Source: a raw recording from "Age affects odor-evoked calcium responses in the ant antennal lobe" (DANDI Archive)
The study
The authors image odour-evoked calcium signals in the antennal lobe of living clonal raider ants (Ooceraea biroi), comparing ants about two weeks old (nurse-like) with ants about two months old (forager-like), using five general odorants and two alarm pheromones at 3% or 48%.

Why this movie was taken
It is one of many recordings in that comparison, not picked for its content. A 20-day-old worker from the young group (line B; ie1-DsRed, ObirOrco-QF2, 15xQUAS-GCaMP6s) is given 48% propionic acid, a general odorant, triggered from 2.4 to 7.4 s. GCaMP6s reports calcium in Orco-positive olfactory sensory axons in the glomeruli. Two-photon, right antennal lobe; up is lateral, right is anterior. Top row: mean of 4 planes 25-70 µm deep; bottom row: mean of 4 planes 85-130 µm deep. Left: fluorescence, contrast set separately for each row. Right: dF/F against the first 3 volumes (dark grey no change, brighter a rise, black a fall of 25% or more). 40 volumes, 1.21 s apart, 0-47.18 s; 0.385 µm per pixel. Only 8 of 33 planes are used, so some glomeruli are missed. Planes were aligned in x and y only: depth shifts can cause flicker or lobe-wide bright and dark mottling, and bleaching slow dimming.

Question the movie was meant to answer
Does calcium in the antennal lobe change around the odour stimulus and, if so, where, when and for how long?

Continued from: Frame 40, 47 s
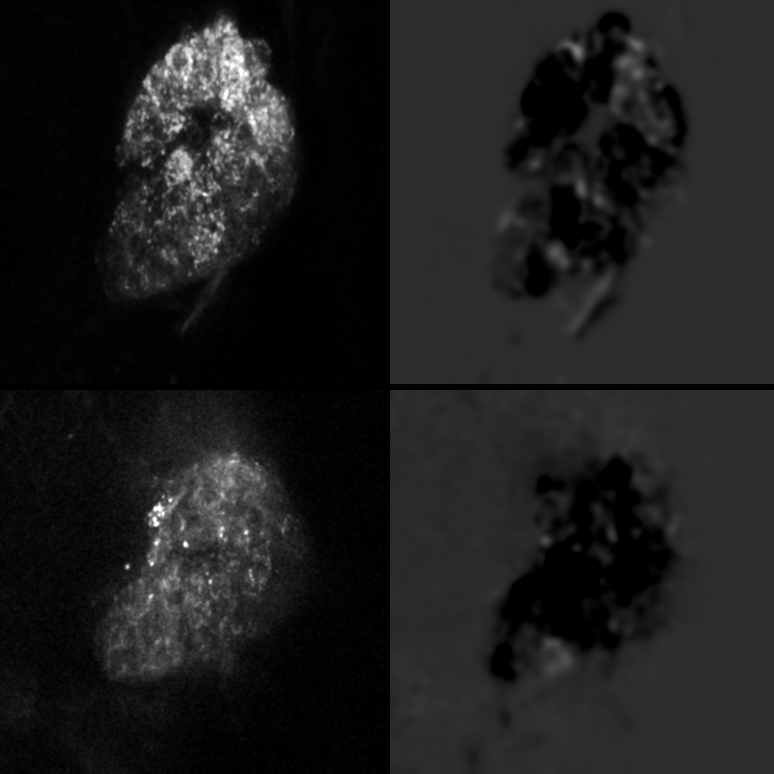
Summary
Axons of Orco-positive sensory neurons carry odour signals from the antenna to antennal-lobe glomeruli, where local interneurons shape them and projection neurons pass them on. GCaMP6s reports calcium in those axons only. Before odour, and at 4 s, no glomerulus stood out as active, but both depths were already 8-10% dimmer than in the first volume, and this dimming began before the trigger. From 5-7 s reporter signal fell further in patches; the losses deepened and merged by 11 s, levelled off at about 13 s some 25% below rest, eased partly between 21 and 29 s, and then persisted to 47 s. The bright glomerulus behind the core was spared until the push. A small posterior-medial structure began to brighten superficially at 5-6 s, during the pulse, and gained a deep counterpart by 10 s, but both fluctuated as surrounding anatomy changed. At 38-39 s the whole lobe was displaced and by 41 s mostly sprang back, probably through the ant's own movement. The gradual loss of the original fine texture and the repeated changes in the medial fibre show that depth shifts, perhaps with some bleaching, shaped much of the signal.

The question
The movie answers partly. It shows no strong, odour-locked glomerular rise in the sampled planes. The preparation could have shown one: in another recording from this ant, 3-hexanone raised calcium from 4.8 s, across nearly all the deep terminals by 7 s. The broad fall steepens during the pulse but begins before it and outlasts offset by almost 40 s, so brief suppression fits poorly. Yet a similar fall over 4-13 s recurs in a second propionic acid trial in this ant and, of varying size, in two other ants, while the two 3-hexanone recordings examined show no comparable early superficial fall. A slow acid-linked effect therefore stays open, without an air control to judge it. The posterior-medial spot (about 30% above rest at 6 s, 60% at 10 s, doubled at 19-21 s) is the best candidate for calcium entry, and its onset fits odour arrival. It halves within single volumes, vanishes at 35 s, returns at 36 s, and no comparable steady spot appears in this ant's other propionic acid trial, so it is not secure. The 39-40 s volumes are unusable for calcium. Weak or unsampled responses remain possible, so this cannot show that propionic acid is ineffective.

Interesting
1. The posterior-medial structure starts to brighten as odour should be arriving. The same place responds strongly to 3-hexanone in this ant, so odour-sensitive axons are there. It could be one glomerulus or two stacked ones. My confidence that a real structure is there is high; that propionic acid raised its calcium, low. Interleaved acid and air trials, with each glomerulus followed through all 33 planes, would test this.

2. The broad loss is slow, partly reversible and repeats across acid trials, while the glomerulus behind the core keeps its signal. Inhibition or acidification could spare some axons, or that glomerulus may simply be tall enough to tolerate depth shifts and the loss be drift and bleaching. The pattern is clear but its cause is not. Air trials, a calcium-insensitive reference in the same axons, GABA-receptor blockers and a pH sensor would separate these explanations.

3. The brain is pushed at 38-39 s and recoils within about two volumes. Muscle contraction or a haemolymph pulse could do this. Similar brief pushes occur at 25 s in this ant's 3-hexanone recording and at 34-35 s in another ant, so they keep no fixed time after odour and are probably spontaneous. I am confident of the displacement, not of its source. Simultaneous video of the head and body would test it.

